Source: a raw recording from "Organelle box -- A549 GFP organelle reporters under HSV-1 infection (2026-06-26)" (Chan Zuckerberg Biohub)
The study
Live human A549 lung adenocarcinoma cells, each well carrying one GFP-tagged organelle marker, are left uninfected or infected with mCherry-tagged herpes simplex virus 1 (HSV-1) at MOI 3, and imaged by spinning-disk confocal every 3 h.

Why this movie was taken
It is one of 9 uninfected control fields (well A5) for the G3BP1 marker, to compare with 32 infected fields (wells B5, C5); nobody chose it for what it shows. Four panels of one field: top left, GFP-G3BP1 (a marker for stress granules), maximum projection that may not span the cells' whole depth; top right, label-free phase, one plane; bottom left, the viral mCherry channel, one plane; bottom right, Hoechst (DNA), one plane. Seven frames, at 0, 3, 6, 9, 12, 15 and 18 h after virus was added to the infected wells; no virus was added here. 0.352 µm per pixel. Contrast is fixed, gamma 0.7; the brightest parts can saturate. No correction for bleaching, drift or focus. Cells can move, divide or detach unseen between frames. Fields of one well may overlap and are not independent replicates.

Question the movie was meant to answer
Without virus, how do the distribution and brightness of GFP-G3BP1, the cells' shape and number, and their nuclei behave over 18 h, and does anything change?

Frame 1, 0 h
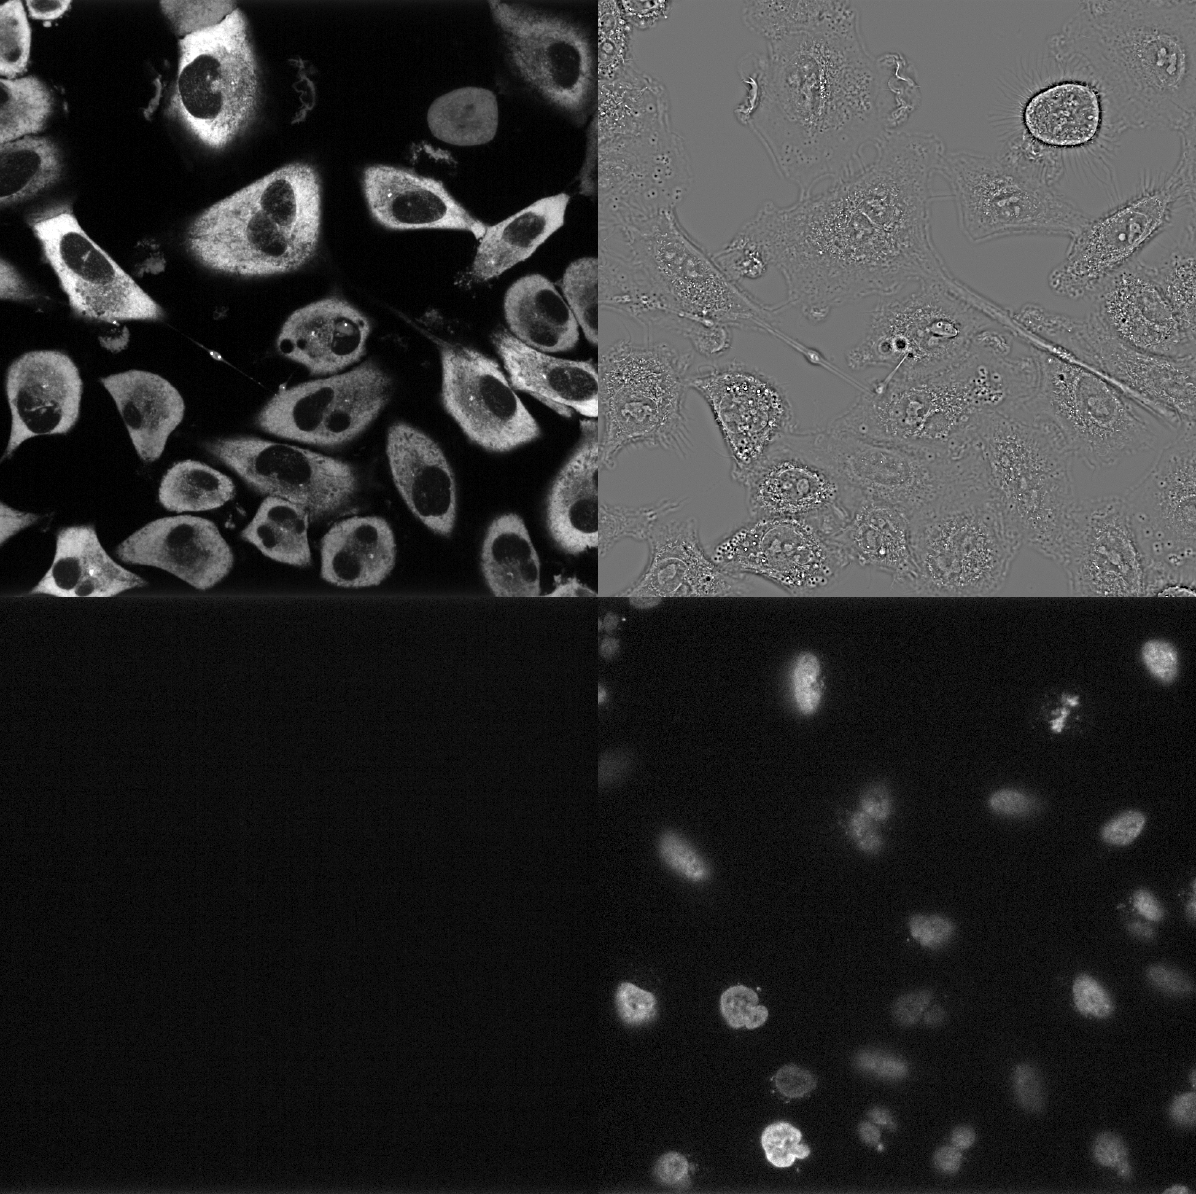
These A549 lung carcinoma cells carry GFP-tagged G3BP1, an RNA-binding protein that normally stays dispersed in the cytoplasm. From other work, when stress stalls translation initiation and mRNAs are released from polysomes, G3BP1 binds the exposed RNA and condenses with it into stress granules. Viral double-stranded RNA can trigger this through PKR and eIF2α phosphorylation, and HSV-1 encodes proteins that counter it. This uninfected well tests how much the cells change on their own.

At the start the cells are mostly unstressed by this measure: G3BP1 fills the cytoplasm smoothly and is largely excluded from nuclei, with expression varying between cells. A few cells hold one or several bright puncta, often beside the nucleus; these could be small granules, aggregates or vesicular material, and the marker alone cannot decide. The mCherry channel is empty, as expected without virus.

Most cells are spread and adherent, but one has rounded up on radiating retraction fibres. Its chromatin is clumped and G3BP1 spreads throughout it, so it is probably in mitosis with its nuclear envelope gone; the irregular DNA suggests early or faulty chromosome alignment. Several neighbours have lobed or multiple nuclei, perhaps from earlier failed divisions, and one cell contains large vacuoles.

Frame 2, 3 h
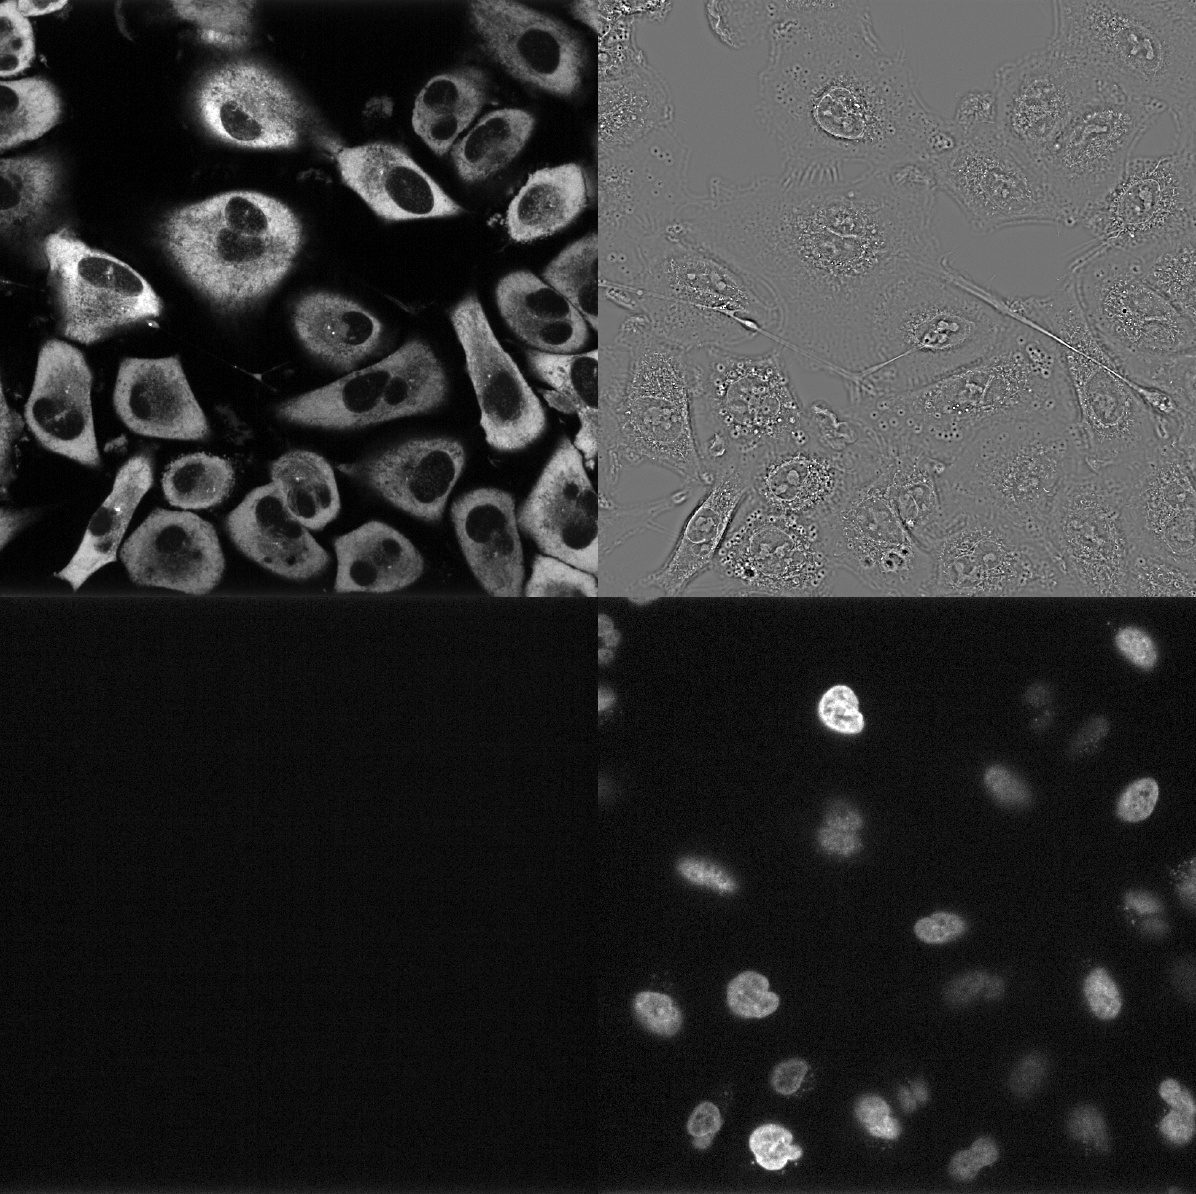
The mitotic cell appears to have finished dividing: in its place two neighbouring, spread cells now exclude G3BP1 from their nuclei, so nuclear envelopes have probably re-formed. One has a nucleus split into lobes, which fits the irregular chromosomes seen earlier and suggests imperfect segregation, though the division itself fell between frames.

The other cells keep crawling and reshaping, as expected of healthy adherent A549 cells. The vacuolated cell has lost its large vacuoles and spread out, so that state was reversible; the vacuoles may have shrunk, fused or emptied. The cell beside a long beaded strand has broadened. A bead now lies against the cell body, roughly 25 µm nearer than before, yet the thin strand still runs on to nearly the same distant point. The strand has therefore not been pulled in; the bead may have slid along it, or this may be a different bead.

G3BP1 stays diffuse, with only a few small puncta, so there is no general stress-granule response. One upper cell's nucleus is brighter and sharply textured; a nucleus moving into the Hoechst focal plane, replicated DNA or chromatin compaction could each look like this. The mCherry channel remains empty.

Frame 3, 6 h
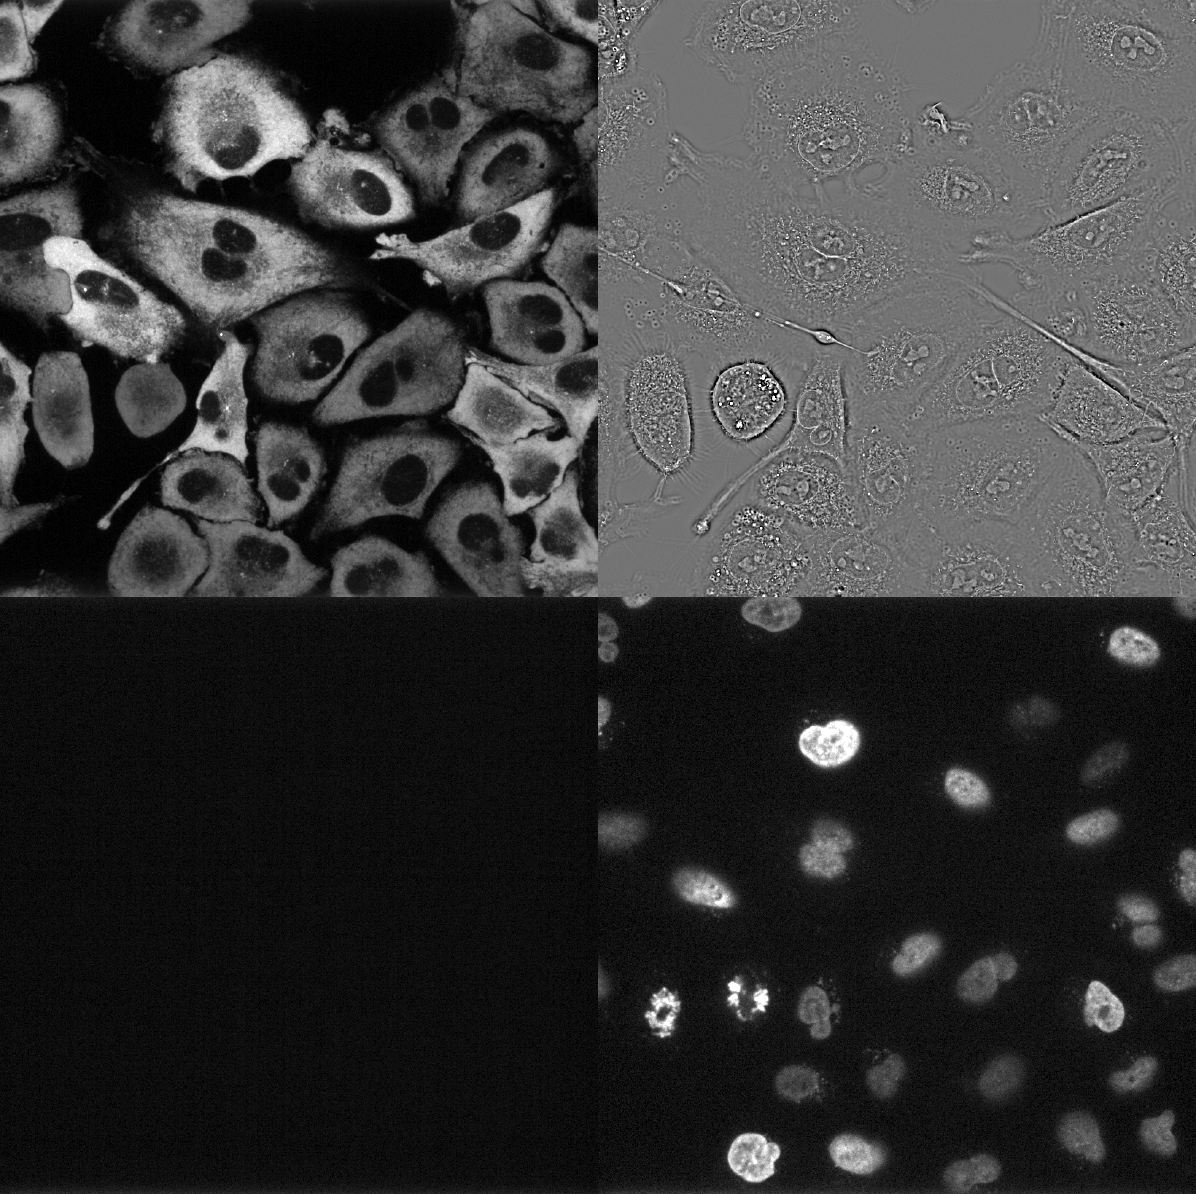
Two neighbouring cells at the left have entered mitosis, so the culture is still cycling. Both had intact interphase nuclei at 3 h. Now their chromatin is condensed into bright, clumped rings, and G3BP1 fills the cells without a nuclear gap, which shows that the nuclear envelopes have broken down. The rings fit prometaphase chromosomes arranged around a spindle seen roughly end-on. One cell is nearly round, while the other is still elongated and edged with fine retraction fibres. G3BP1 stays smooth in both, so this remodelling does not cause visible granule assembly.

At the right edge, a large cell with a deeply lobed or double nucleus has given way to two smaller cells, each with one indented nucleus that excludes G3BP1, so it probably divided between frames, although a cell crawling in from outside cannot be excluded.

The narrow lower cell has crawled up between its neighbours, leaving a long bulb-tipped tail pointing back toward its old position, probably because its rear adhesions released slowly. Its perinuclear puncta moved with it. Elsewhere cells spread and reshape, with G3BP1 diffuse and mCherry empty. The upper cell with the bright nucleus remains well spread, which argues against death-related chromatin compaction.

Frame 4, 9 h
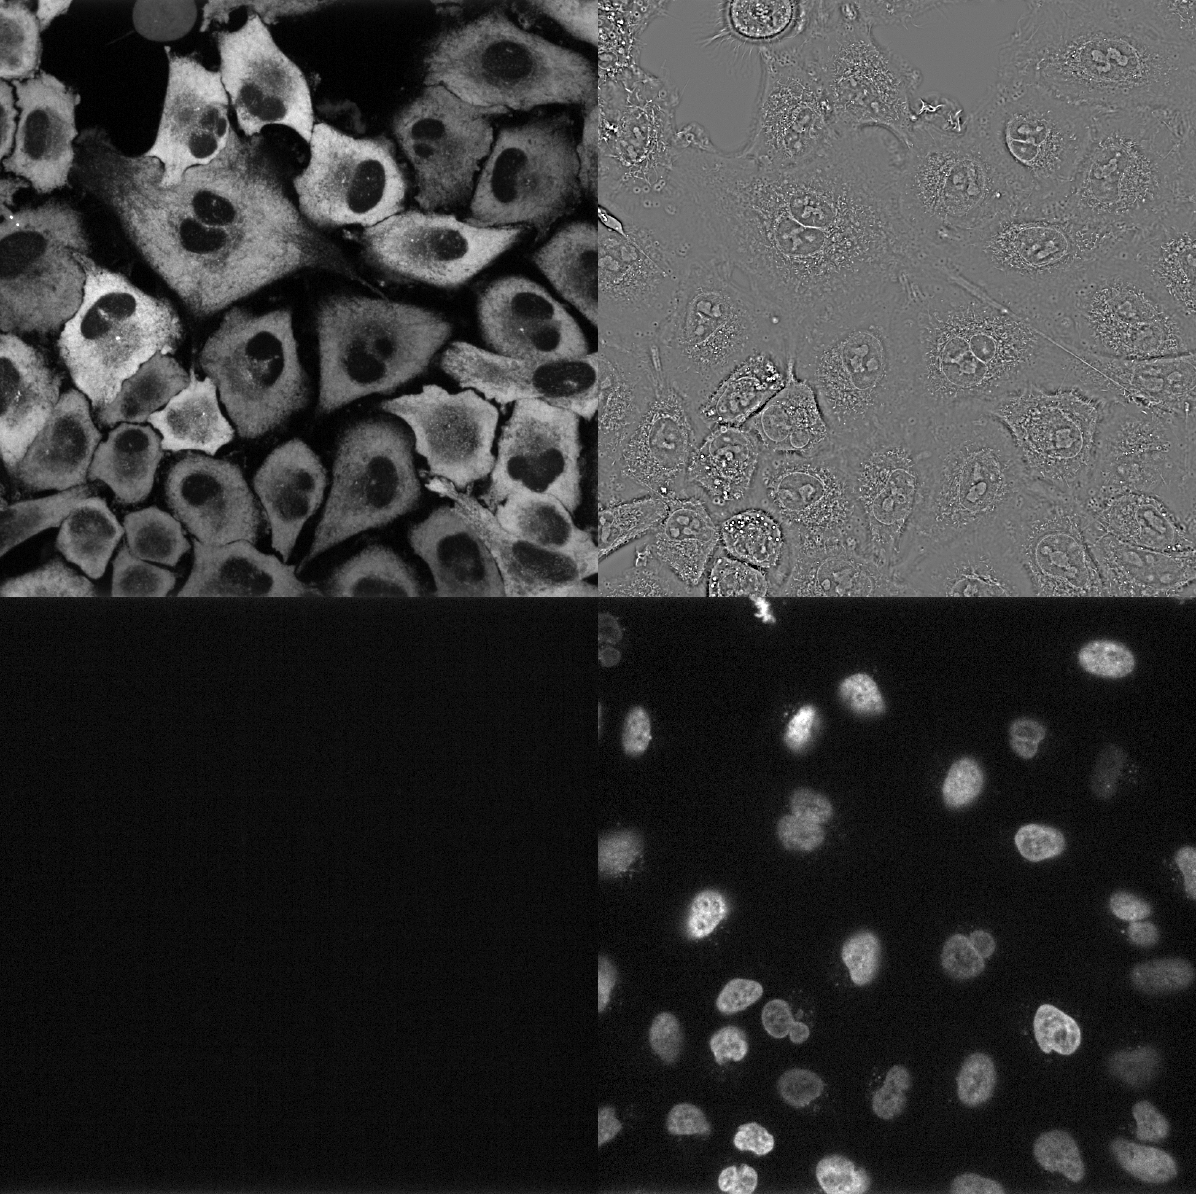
The culture is now dividing faster than any visible loss of cells. The two mitotic cells at the left have apparently finished: smaller, spread cells occupy their area, with separate nuclei that exclude G3BP1 again, so envelopes have re-formed. Division fell between frames, so the exact pairing of daughters is inferred. The bright-nucleus cell near the top has been replaced by two similarly G3BP1-rich cells, and the bright, lobed-nucleus cell at the lower edge by a small, compact pair, so both probably divided too. Those bright nuclei may have held replicated, pre-mitotic DNA, though Hoechst signal has risen across the whole field and focus could also contribute.

A spread cell at the top edge has probably now entered mitosis, rounding on retraction fibres with chromosomes in a compact, irregular bar and G3BP1 throughout. The narrow cell has lost its tail and become compact, probably by rear retraction. G3BP1 stays diffuse apart from scattered puncta, and mCherry stays empty, so crowding from proliferation has not triggered a general stress-granule response.

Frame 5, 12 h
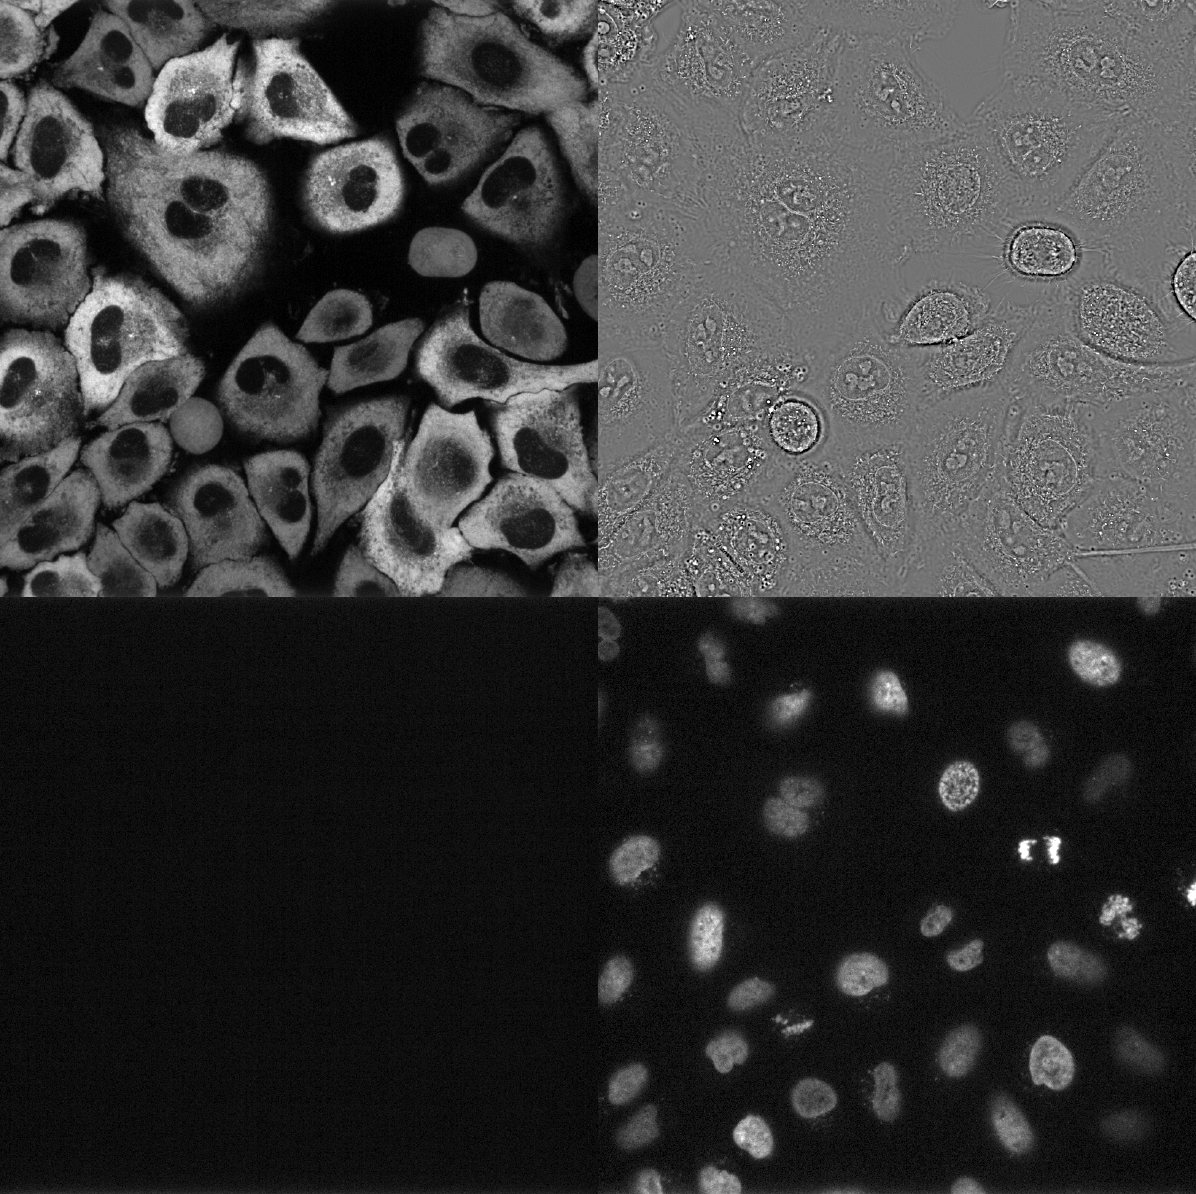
A wave of cells has entered division, and one is caught in anaphase: its sister chromosomes have separated into two parallel bars, the cell is lengthening along that axis, and no furrow is visible yet. A round cell to its lower left has an irregular chromosome bar, consistent with incomplete alignment. It stands where the compact narrow cell was, so it is probably that cell, which had a lobed nucleus at 9 h. Another cell is rounding at the right edge. Beside that one, a cell that had a split nucleus at 9 h now has two groups of condensed clumps, so lobed or split nuclei do not stop cells entering mitosis. The squared-off cell above the anaphase cell has sharply granular chromatin but still excludes G3BP1 from its nucleus, which suggests prophase.

Two small cells replace a lobed-nucleus cell near the centre, and two more lie near the earlier mitotic cell at the top, so both probably divided. G3BP1 is about one-third dimmer in the anaphase and lower-left rounded cells than in their probable 9 h precursors, perhaps because it spreads into the former nuclear space and a taller cell, or because the projection misses depth. Only scattered puncta persist, mCherry stays empty, and no cell is clearly dying.

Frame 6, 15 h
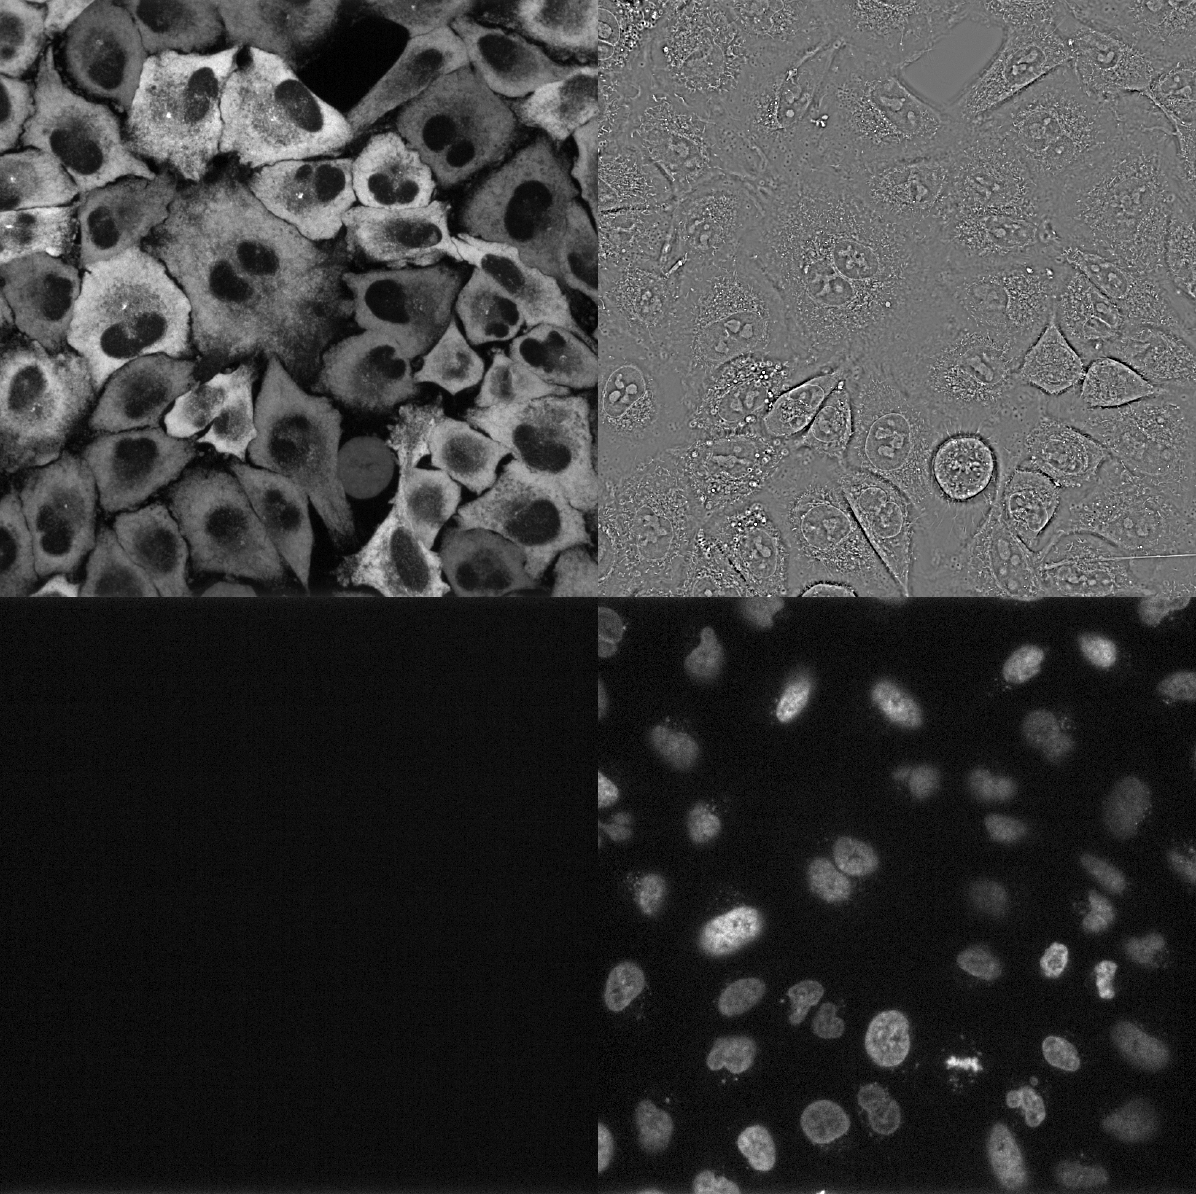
The mitotic wave has mostly resolved into daughter cells, which spread into the remaining gaps. The round cell with misaligned chromosomes at the left has been replaced by a small pair, one with a bent nucleus and the other notched, so faulty alignment probably did not block mitotic exit. A large cell with a bright interphase nucleus at the lower right has also given way to two small cells; one has a lobed nucleus with a separate small DNA body beside it, perhaps a micronucleus. The squared-off, anaphase and multilobed mitotic cells are gone, with several smaller cells in their area; exact parentage is uncertain. A compact angular pair nearby, with bright nuclei, probably divided recently.

An elongated cell at lower centre has rounded into mitosis: its chromosomes form a plate with stray pieces beside it, suggesting incomplete alignment. A second rounded cell with bright DNA is cut off by the bottom edge and is probably mitotic too. G3BP1 is dim in the lower-centre cell, whereas the left pair has brightened again while respreading, so mitotic dimming probably reflects shape and redistribution rather than protein loss. G3BP1 otherwise stays diffuse with scattered puncta, and mCherry stays empty: neither proliferation nor crowding triggers widespread stress granules.

